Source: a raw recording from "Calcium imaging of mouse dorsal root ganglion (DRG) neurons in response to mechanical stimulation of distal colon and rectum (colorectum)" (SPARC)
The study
The authors take out mouse colorectum with its spinal nerves and T12 to S1 DRGs still connected, keep them in 32–34°C Krebs solution, stimulate the colorectum mechanically (distension, mucosal shear) and then chemically, and image sensory neurons in the ganglia to characterise colorectal afferents and where they lie.

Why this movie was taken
It is one of many recordings covering ganglia, mice and stimuli, not chosen for what it shows. S1 DRG, female, 18.2 weeks, saline group. VGLUT2 neurons express GCaMP6f (brighter when calcium rises); widefield. The stimulus, read from the file name, is probably graded colorectal distension (15 to 60 mmHg steps); onset times are not recorded. Only a small share of the neurons serve the colon. Top: fluorescence as deposited, reduced in size. Bottom: same field, aligned, each spot's rise over baseline relative to its surroundings (black none, white 4%), lightly smoothed; it hides field-wide changes, and focus shifts, movement or debris can light it up. Rings or crescents there when tissue shifts are probably dust. 175 frames, 0 to about 35 s (timing from this mouse's other recordings); one frame in 12 kept, so brief events may be missed. Scale not recorded.

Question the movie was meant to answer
Do any neurons in this ganglion change their calcium during the recording, and if so which, when and how?

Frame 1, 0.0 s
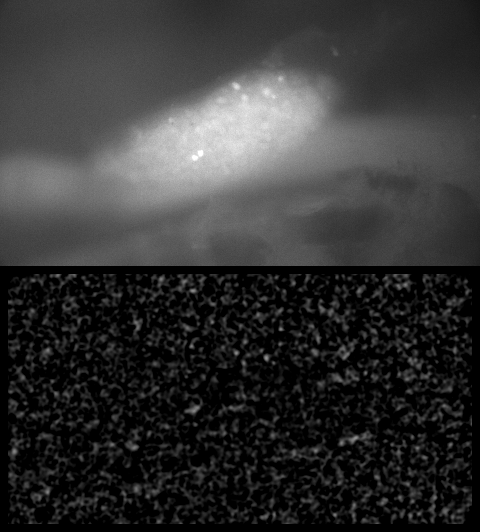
The S1 dorsal root ganglion holds the cell bodies of sensory neurons whose axons split, one branch running to peripheral targets and the other into the spinal cord. Here the ganglion is the bright oval body, continuous at its ends with paler, out-of-focus tissue that is probably nerve root and spinal nerve. Most of these neurons use VGLUT2 to load glutamate, so GCaMP6f should report calcium in many of them, but only a few supply the colorectum. When distension stretches the colorectal wall, mechanically gated channels in the endings depolarise them. The resulting spikes travel up the axon and can invade the soma, where voltage-gated calcium channels open; each burst should appear as a fast rise and a slower decay in a single round cell.

At the start the ganglion looks quiet. Its somata merge into a diffuse glow, while an adjacent pair in the middle and several cells along one margin stand out. Such steady brightness could mean high resting calcium, strong indicator expression, shallow position or poor health, and one frame cannot separate these. The rise map is only faint mottling, with weak flecks also outside the ganglion, so no neuron is convincingly active yet.

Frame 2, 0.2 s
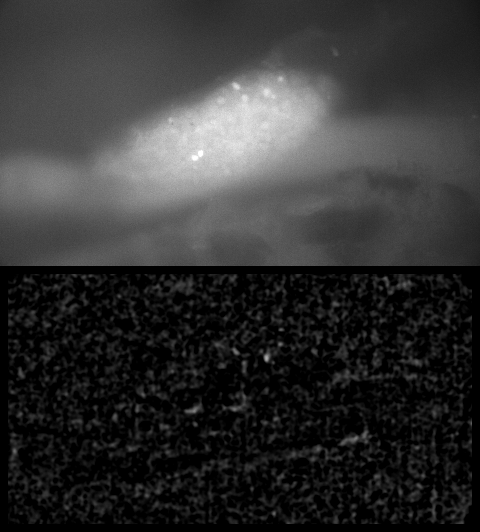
The ganglion remains essentially quiet over this fifth of a second, with no soma clearly brightening in the fluorescence itself. GCaMP6f can rise within this time after a burst, so a strongly firing neuron could already show here, although a single spike might be lost in the diffuse glow from deeper cells.

The one candidate is a bright cell near the upper margin, where a small spot in the rise map stands out slightly better than before. It was already faintly present at the start, and weak flecks now also lie on or beside neighbouring bright cells. Streaks within the ganglion and along the tissue below it persist too. Because non-neuronal edges share the change, slight tissue movement or a focus shift explains it better than several neurons firing together. A real response in the marginal cell should next grow to fill its round soma and then decay.

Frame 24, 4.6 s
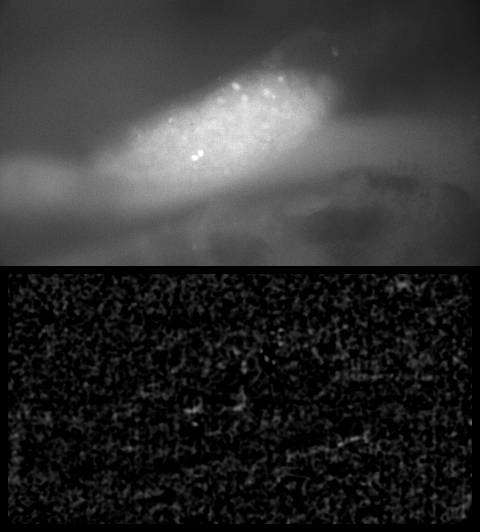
The ganglion stays quiet for these four and a half seconds, with no soma showing the fast rise and slower decay expected from a burst of spikes. The marginal cell flagged earlier fails the test set for it: its spot never spreads to fill the round soma, and it weakens unevenly until it is barely above the mottling. A calcium transient already decaying when recording began could fade like this, but a signal confined to a fleck on a bright cell is more likely a small movement or focus change.

The crescents inside the ganglion and the streak in the tissue below it hold their places throughout, which fits displaced edges or dust better than firing neurons. The adjacent bright pair also stays steady, so its brightness is resting fluorescence, not a response.

Such silence is plausible, since most uninjured sensory neurons fire little without a stimulus. Distension has probably not begun, or is still below threshold for any colorectal afferents in view.

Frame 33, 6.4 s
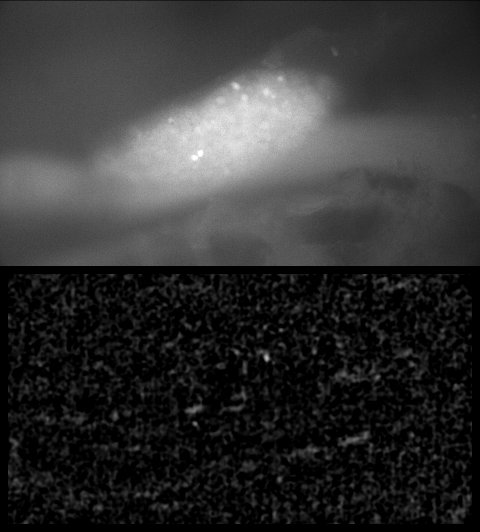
One neuron may be starting to respond, while the rest of the ganglion stays quiet. A bright soma just inside the upper margin carried only a fleck in the rise map until about 5.2 s. The fleck then strengthens over roughly a second into the brightest spot in the field, while flecks on neighbouring bright cells flicker or fade. If real, this gradual climb suggests that calcium is building up over repeated spikes, since GCaMP6f would report a single brief burst faster.

The evidence is still weak. The signal is a few percent at most, passes through a crescent-like shape, does not clearly fill the soma, and the cell looks no brighter in the fluorescence itself. Streaks in non-neuronal tissue also thicken by the end, and the ganglion itself begins a very slight, sustained shift at about 4.8 s, just before the climb, so movement of a bright cell could produce the same signal. The shift could be the colorectum starting to pull on its nerve as it fills, but it is too small here to date a distension.

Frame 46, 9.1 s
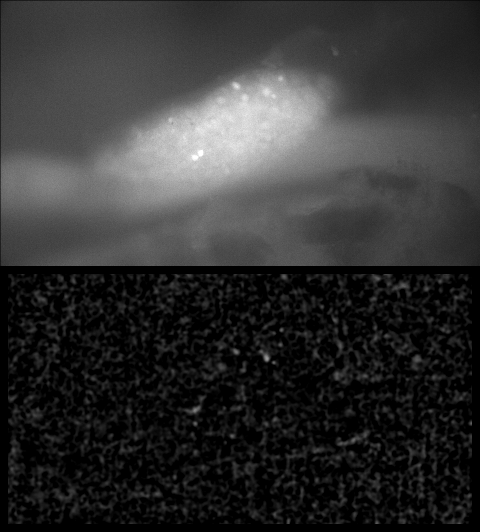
A neuron just below the bright central pair probably fires for the first time, with a small, brief calcium transient. Its compact, round spot is absent at 8.0 s, appears within about 0.2 s at 8.4 to 8.6 s, and has mostly faded by 9.1 s. A rise that fast with a slower fall suits one or a few spikes letting in calcium that pumps then clear. The rise is only about 1.5% and the soma is not obvious in the fluorescence, so a single event leaves room for doubt.

The upper-margin candidate behaves differently. Its signal levels off instead of building, splits into two adjacent spots that are brightest near 7.6 s, then shrinks back to one by 9.1 s. Calcium flooding a soma should brighten the whole round cell, so a patch that changes shape fits a small shift of a bright cell better than sustained firing. One point still favours activity: the signal persists while the streak in the tissue below thins, so the two do not simply rise and fall together.

The ganglion stays very slightly displaced throughout. No group of neurons is recruited as a strong distension might do.

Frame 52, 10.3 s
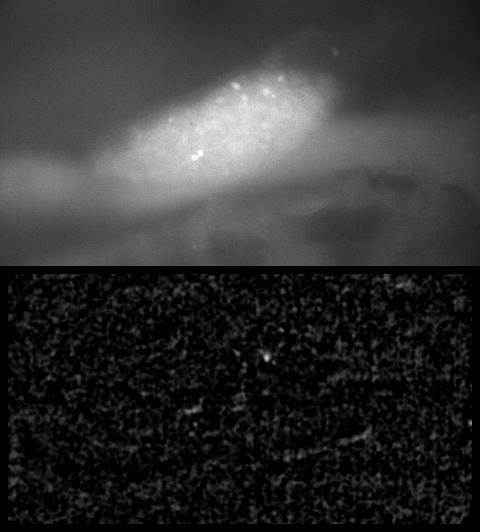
The neuron just below the bright central pair fires again, more strongly than at 8.6 s. Its spot returns at 9.5 s, peaks near 9.7 s at over 2%, and then fades smoothly, still visible at 10.1 s and weak by 10.3 s. A repeat at exactly the same compact, round site, each time with a fast rise and slower fall, suits spikes invading one small soma; debris or a shift of the pair would not be expected to reproduce that shape and time course. The soma is still hard to pick out in the fluorescence because glow from deeper cells dilutes so small a change.

The ganglion slips back to its starting position at about 9.8 s, so the slight displacement since 4.8 s lasted about five seconds and ends as the neuron stops. If that displacement is the colorectum pulling on its nerve, both events fell late in a mild distension, but two events cannot establish the link.

The upper-margin candidate also strengthens, between about 9.7 and 10.1 s, and remains a compact spot at 10.3 s. Low-rate firing could do this, but the streak in the tissue below lengthens over the same interval and the cell does not visibly brighten, so movement remains a serious alternative.

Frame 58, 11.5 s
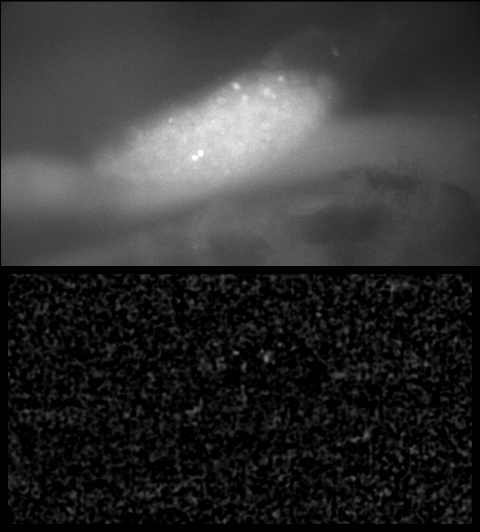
The neuron just below the bright central pair finishes clearing its calcium and no neuron gains a new response, so the ganglion drifts back toward quiet. Its signal falls smoothly to nothing by about 11.1 s with no further peak, as pumps, buffers and GCaMP6f's own decay would produce once spiking stops. The faint dot that lingers nearby lies on the bright pair itself, so it is not continued firing.

The candidate soma near the upper margin loses strength after 10.5 s, flickers, and is weak by 11.5 s. Clearing of a small calcium load could produce such a decline. However, the crescent beside the central pair and the non-neuronal streak below the ganglion also dim by 11.5 s, along with the background mottling, as the ganglion starts to shift again from about 11.2 s. That shared, late drop is therefore tissue movement, and only the candidate's earlier weakening could be its own.

This shift follows the first after a rest of about a second and a half. It may mark a second distension, although no afferent has yet answered it.

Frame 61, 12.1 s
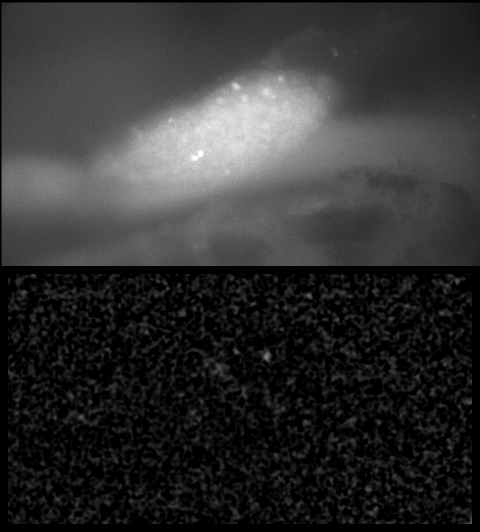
The candidate neuron near the upper margin keeps a small calcium-like signal while most other signals in the field fall away, so it now looks more like genuine, weak activity. Its spot stays compact and roughly constant from 11.5 to 12.1 s, whereas the non-neuronal streak below the ganglion shrinks to a dot and is gone by 12.1 s, and the crescent beside the central pair disappears. The ganglion is moving through its largest shift so far, and this realigns fixed dust and edges. If the same movement were lighting the candidate, its spot should have changed with them.

A plateau this low could mean sparse spikes topping up calcium as fast as pumps clear it. Yet the spot covers only part of the soma, and the cell does not visibly brighten in the fluorescence, so a lasting small focus change at this bright cell remains possible.

A faint, diffuse patch near a neighbouring marginal cell at 12.1 s barely exceeds the mottling. If the shift reflects the colorectum being distended, no afferent in view has responded to it yet.

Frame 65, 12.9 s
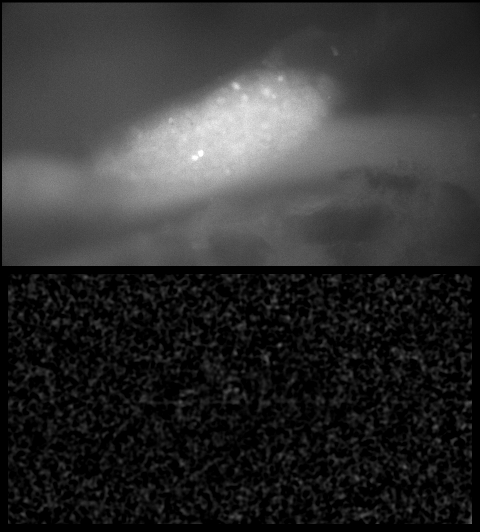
The candidate neuron near the upper margin loses its small signal, and no other neuron takes over with a convincing response. Its spot holds until about 12.3 s, softens by 12.5 s, then fades to a trace by 12.9 s. If the plateau came from sparse spiking, a pause would let pumps and buffers clear the calcium about this fast, but a small refocusing of this bright cell would look the same. The cell's steady brightness in the fluorescence still leaves my "more like genuine" reading unproven.

The diffuse patch near the neighbouring marginal cell lasts until about 12.7 s and then weakens, so it was more than single-frame mottling. Its breadth could mean a deeper neuron blurred by scattering, or uneven focus. As these signals fade, faint flecks appear mid-ganglion alongside a straight line across the field, probably a camera or alignment effect. They are therefore poor evidence of recruitment by distension.

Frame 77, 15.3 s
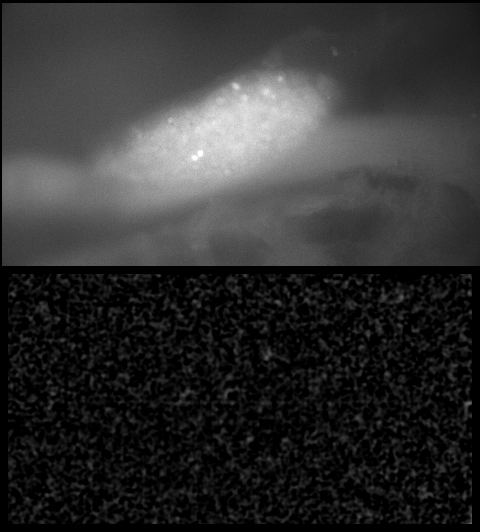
The neuron just below the bright central pair fires again, briefly. The sharp dot at 14.7 to 14.9 s occupies the same small, round site as the transients of 8.6 and 9.7 s; it rises within about 0.2 s and fades by about 15.3 s. That is not too quick for GCaMP6f, which follows single spikes at up to 4 Hz in DRG somata of this kind of preparation (PMC6513768), so one or a few spikes would explain it.

A second, weaker site near the lower margin also flickers, at about 13.3 s and again from 14.7 s, at about 1%. No soma stands out there, so it may be a deeper neuron, but noise remains possible.

The candidate near the upper margin regains a weak signal, so the loss at 12.9 s was only a dip. Its spot is clearest at about 14.1 to 14.5 s and softens by 15.3 s. The slow rise, small patch and unchanged fluorescence fit focus drift over a bright cell as well as low-rate spiking.

The ganglion holds its displaced position throughout. If this is a second, stronger distension, it has so far drawn only one brief, late response. The mid-ganglion arcs keep their shape and place, which fits dust or fixed edges.

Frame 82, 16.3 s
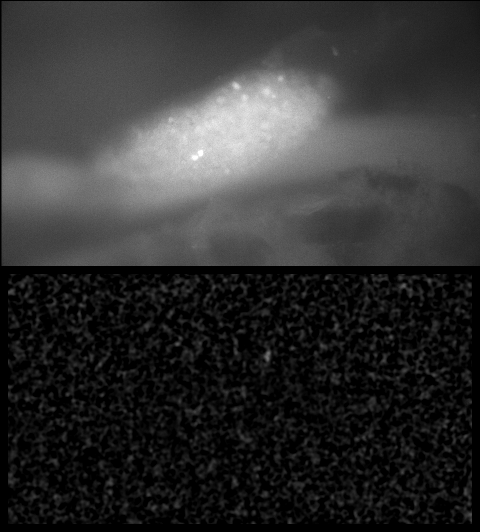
A deeper neuron near the lower margin probably fires. The spot there is faint at 15.3 s, bright at 15.5 to 15.7 s, weaker at 15.9 s and close to background by 16.1 s. It repeats flickers seen at the same place over the last few seconds, and it fades before the mid-ganglion arcs do, so tissue shift does not explain it. No soma stands out in the fluorescence, as expected if the cell lies below the focal plane and its light is scattered, but debris is not fully excluded.

The candidate neuron near the upper margin may again be raising its calcium slightly. Its signal is a faint blur at 15.5 to 15.7 s, then becomes compact by 15.9 s and strengthens to 16.3 s. The arcs vanish at 16.3 s while this spot persists. The ganglion slips most of the way back toward its starting position at that moment, so the arcs are dust realigned by movement and not cells clearing calcium. Low-rate spiking in the candidate therefore remains possible, but the spot is narrower than the soma and the cell is no brighter in the fluorescence.

The displacement lasted about five seconds, like the first one. If it was a second distension, it has just ended.

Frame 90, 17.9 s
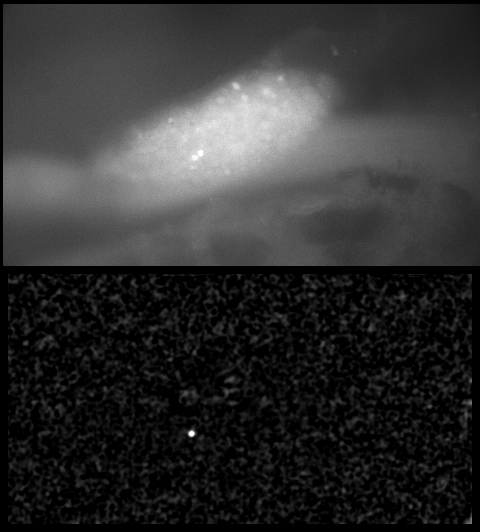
The neuron just below the bright central pair now fires hard, giving by far its strongest response so far. Its spot is absent at 17.3 s, bright at 17.7 s and brighter and rounder by 17.9 s, at or above the map's 4% ceiling, and its small soma now stands out in the fluorescence itself. A rise within about 0.4 s fits a burst of spikes opening voltage-gated calcium channels faster than pumps can clear the load. The ganglion shifts abruptly at 17.9 s, raising faint arcs elsewhere, but the spot was already present at 17.7 s while the rest of the map was quiet, so movement alone explains it poorly.

This is the third such displacement, each farther than the last and about six and a half seconds after the one before. Rising pressure steps pulling on the attached nerve would produce this pattern; in earlier work with this preparation, distension was given as 5-second steps of 15 to 60 mmHg (PMC6513768). The neuron is therefore a plausible stretch-sensitive colorectal afferent, although the pressure itself is not recorded.

The lower-margin site brightens once more near 16.7 s and fades before the shift. The upper-margin candidate fades from 16.5 s and is lost by 17.7 s. That cell and its neighbours look softer at 17.9 s, so focus change is the likelier source of its flicker.

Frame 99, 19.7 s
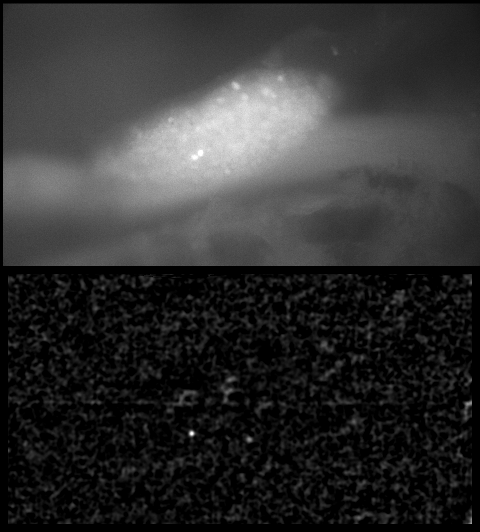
The neuron just below the bright central pair completes a large calcium transient. Its signal keeps growing until about 18.7 s, then shrinks steadily through 19.7 s, when its soma no longer stands out in the fluorescence. The map clips at 4%, so the true peak is unknown. Firing probably continued for up to a second, then stopped or slowed, letting pumps and buffers clear calcium. GCaMP6f's own decay also shapes this fall.

The ganglion stays displaced and the mid-ganglion arcs persist as the neuron dims, so movement does not explain its time course. If the displacement reports a held distension, the cell fired most at its onset and then slackened under continuing stretch. That would fit an adapting stretch-sensitive afferent, but irregular spontaneous firing is not excluded.

The weak site near the lower margin brightens twice, near 18.7 s and again at 19.7 s. It has done so several times before at the same place, so a deeper, irregularly firing neuron is the best reading, although no distinct soma brightens there. The upper-margin candidate stays silent.

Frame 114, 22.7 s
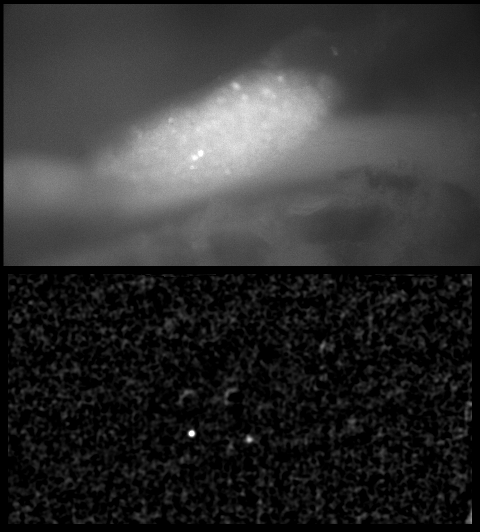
The neuron just below the bright central pair keeps firing in a series of bursts. Its signal rebounds by 20.1 s, shrinks to a small dot by about 21.1 s, climbs past the map's ceiling by 21.7 to 22.1 s, dips, and is high again at 22.7 s, when its soma again stands out in the fluorescence. New bursts, roughly one every 0.8 to 1.6 s, probably reload calcium before pumps clear the previous load. The ganglion stays displaced throughout, so the repetition fits continuing stretch that drives the cell irregularly better than a purely rapidly adapting response. Rhythmic spontaneous firing remains possible.

The neuron near the lower margin is now a stronger case. Its spot at 19.7 s fades by 20.7 s, returns from 21.3 s and brightens to its strongest so far at about 22.5 s, while the mid-ganglion arcs weaken, so their shift does not explain it. No distinct soma brightens there, so the cell may be deeper. Its rise overlaps the first neuron's rebound, which hints at shared input, but it has also been active when the first neuron was silent, so one coincidence cannot establish it.

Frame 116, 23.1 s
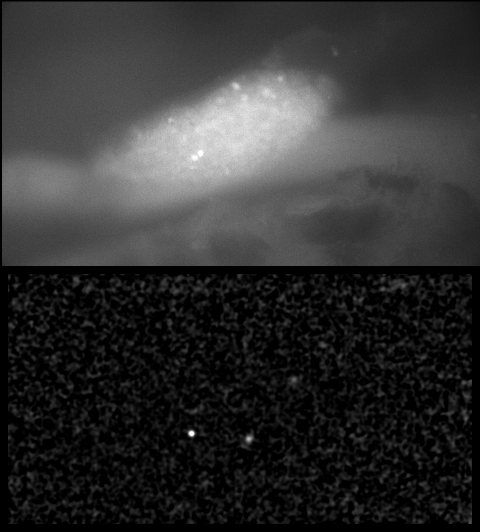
The neuron just below the bright central pair starts to lose calcium as the ganglion returns toward rest. Its signal stays at the map's ceiling at 22.7 and 22.9 s, then narrows slightly by 23.1 s, and its soma no longer stands out clearly in the fluorescence. The ganglion springs back by roughly half a cell's width at 22.9 s, after about five seconds of displacement, and the mid-ganglion arcs nearly vanish with it. If this is the end of a third pressure step, reduced stretch would slow the firing, so that pumps and buffers remove calcium faster than spikes admit it. Changed focus could add to the dimming.

The second neuron, near the lower margin, does not fall with it. Its weaker spot dips at 22.9 s but is broad and clear again at 23.1 s, despite the movement. That strengthens the case for real calcium in a deeper cell blurred by scattering. The two neurons may share an input yet adapt differently, but this interval is too short to tell.

A faint, soft spot appears at 23.1 s in the half of the ganglion nearer the cluster of bright marginal somata. A further neuron could be firing weakly, but one weak frame does not establish recruitment by distension.

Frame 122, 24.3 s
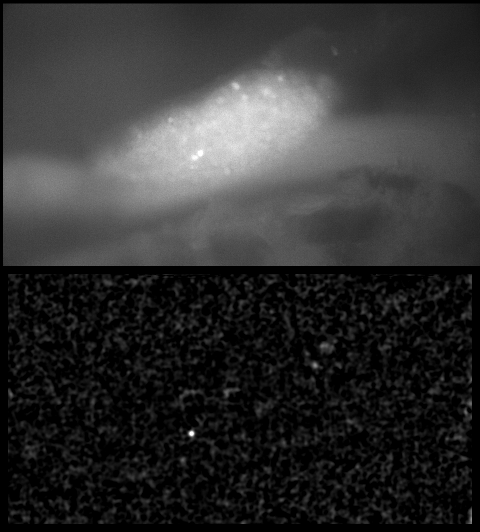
The neuron just below the bright central pair fires again while the ganglion is back near rest, and its two weaker companions go quiet. Its signal shrinks to a small dot by 23.5 to 23.7 s, then is fuller again from 23.9 to 24.3 s. A new burst probably reloaded the soma before pumps had cleared the last load. Because this begins before the ganglion moves again, the cell's firing is not strictly tied to displacement: it may outlast stretch as an after-discharge, or arise spontaneously.

The second neuron, near the lower margin, weakens from 23.5 s and is close to background by 23.9 s, a smooth decline that suits calcium clearance and GCaMP6f decay after its spikes stop. Its silence as the first neuron rebounds weakens the shared-input idea. The possible third neuron persists at 23.3 s, then fades by 23.7 s, so it was more than a one-frame fleck.

A compact spot near the ganglion's far end shows at 23.5 to 23.7 s, dims, and returns at 24.3 s. The first appearance, fast and brief while the tissue is still, suits a short burst in another neuron. The return coincides with a new, abrupt displacement of the ganglion and a patch at its edge, so movement may contribute there.

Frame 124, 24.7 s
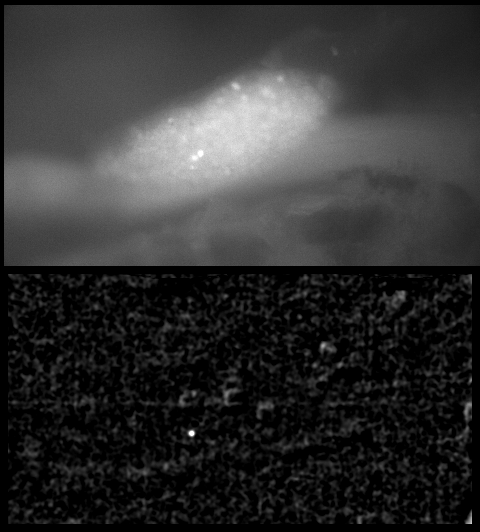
The neuron just below the bright central pair keeps its calcium high, dipping briefly and then firing again. Its signal slackens slightly at 24.5 s and is fuller by 24.7 s, when its small soma stands out more clearly in the fluorescence. Renewed spiking is probably admitting calcium at least as fast as pumps clear it, although clipping hides any change in peak and GCaMP6f's slow decay could sustain part of this.

The ganglion moves to its farthest position yet, and the mid-ganglion arcs sharpen with it as a patch appears outside the ganglion from 24.5 s. If each displacement is a pressure step, this is the fourth and strongest, and the neuron's new burst comes within half a second of its onset. The cell was already active beforehand, however, so the step may only have added to its firing.

The second neuron, near the lower margin, stays silent, so the two cells still show no shared drive. The far-end spot weakens at 24.5 s and is lost by 24.7 s as the arcs strengthen, so movement explains its return poorly. A small calcium transient there is possible but unproven. No wider recruitment is visible yet.

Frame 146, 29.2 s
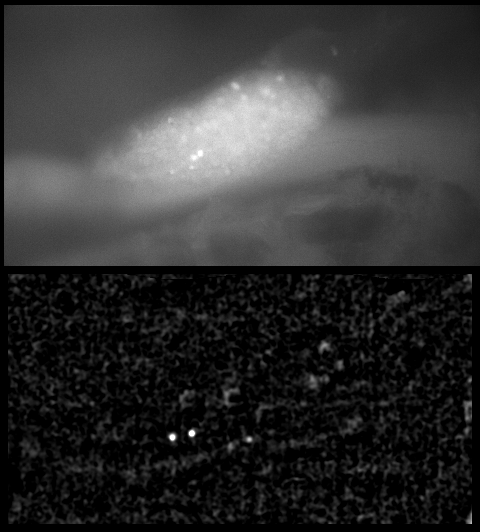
A further neuron joins during the ganglion's largest displacement: a small cell near the lower margin, beside the persistently active one. Its calcium rise starts at about 25.7 s, over a second after the displacement began, and builds in three bursts that peak near 26.2, 27.4 and 28.8 s, each stronger than the last. By 29.2 s it is still near the map's ceiling, and a distinct small soma stands out in the fluorescence itself. Repeated bursts bring in calcium faster than pumps clear it. The first neuron is at its strongest too, pinned at the ceiling from about 25.7 to 29 s, so its firing is probably fast and sustained.

The weaker site farther along the lower margin, the same one seen active since about 13 s, returns from about 25.1 s, dips near 28.3 s and recovers by 29.0 s. It fits intermittent firing in a deeper cell, since the mid-ganglion arcs stay largely steady.

Three cells active together as the ganglion is pulled farthest would suit afferents with different thresholds answering the highest pressure. The late start of the small neighbour fits a high threshold or slow recruitment. But the weaker site also fires without displacement, so spontaneous activity could account for part of the overlap.

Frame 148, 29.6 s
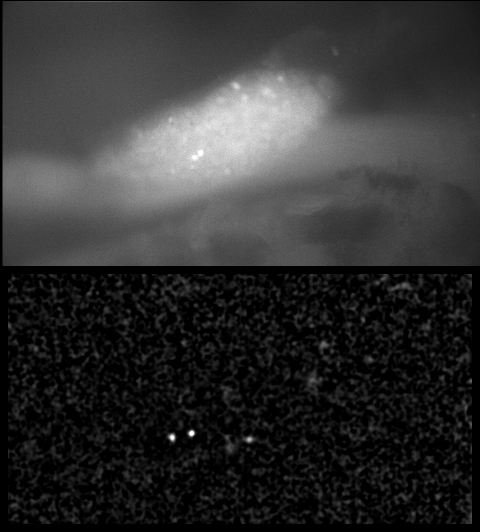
The two strongly active neurons, one just below the bright central pair and its neighbour near the lower margin, begin losing calcium as the ganglion springs back from its largest displacement. Both stay near the map's ceiling, but their spots shrink by 29.6 s, the marginal one more, and their somata stand out less in the fluorescence itself. The ganglion returns toward rest between 29.2 and 29.4 s, again about five seconds after it moved. If that marks the release of the last pressure step, less stretch would slow the spikes and let pumps and buffers gain on calcium entry. Changed focus could dim both cells a little too.

The weaker neuron farther along the lower margin keeps its compact signal while the mid-ganglion arcs fade almost to nothing. That supports real calcium there, probably low-rate firing in a deeper cell, and shows that it does not simply follow the displacement. A diffuse patch beside it also lasts, perhaps another scattered deep neuron, but it matches no distinct soma. Patches near the bright upper-margin cells weaken along with the arcs, so they probably reflect movement and not wider recruitment by distension.

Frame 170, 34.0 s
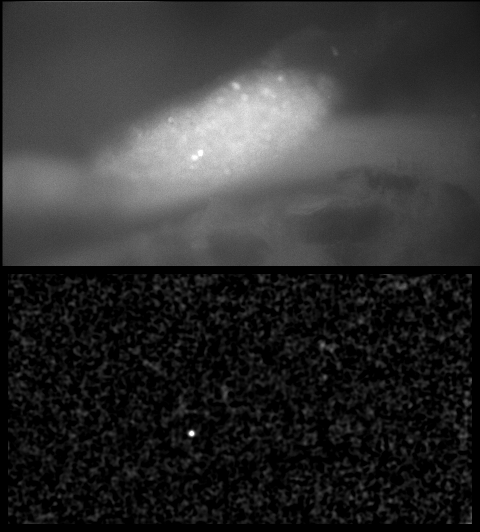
The neuron just below the bright central pair keeps firing in separate bursts after the ganglion has settled near rest, while its two companions mostly fall silent. Its signal drops sharply by 30.4 s, recovers by 31.0 s, sinks to a trace by about 32.3 s, then returns close to the map's ceiling by 33.0 s and holds to 34.0 s. Pumps and buffers probably clear much of the calcium in each pause before new spikes reload the soma. These deep pauses contrast with its unbroken signal while the ganglion was displaced, so the strong, continuous firing belongs to that period. What remains may be after-discharge or spontaneous bursting.

The small neighbour fades steadily to a trace by 31.8 s, and its soma is lost from the fluorescence. A smooth decline over two to three seconds after the ganglion's return is what clearance would give once its spikes stop.

The weaker lower-margin site holds until about 31.2 s and is gone by 31.8 s, but flickers again near 33.6 s. It was therefore paused, not silenced, and irregular firing independent of the displacement explains it best.

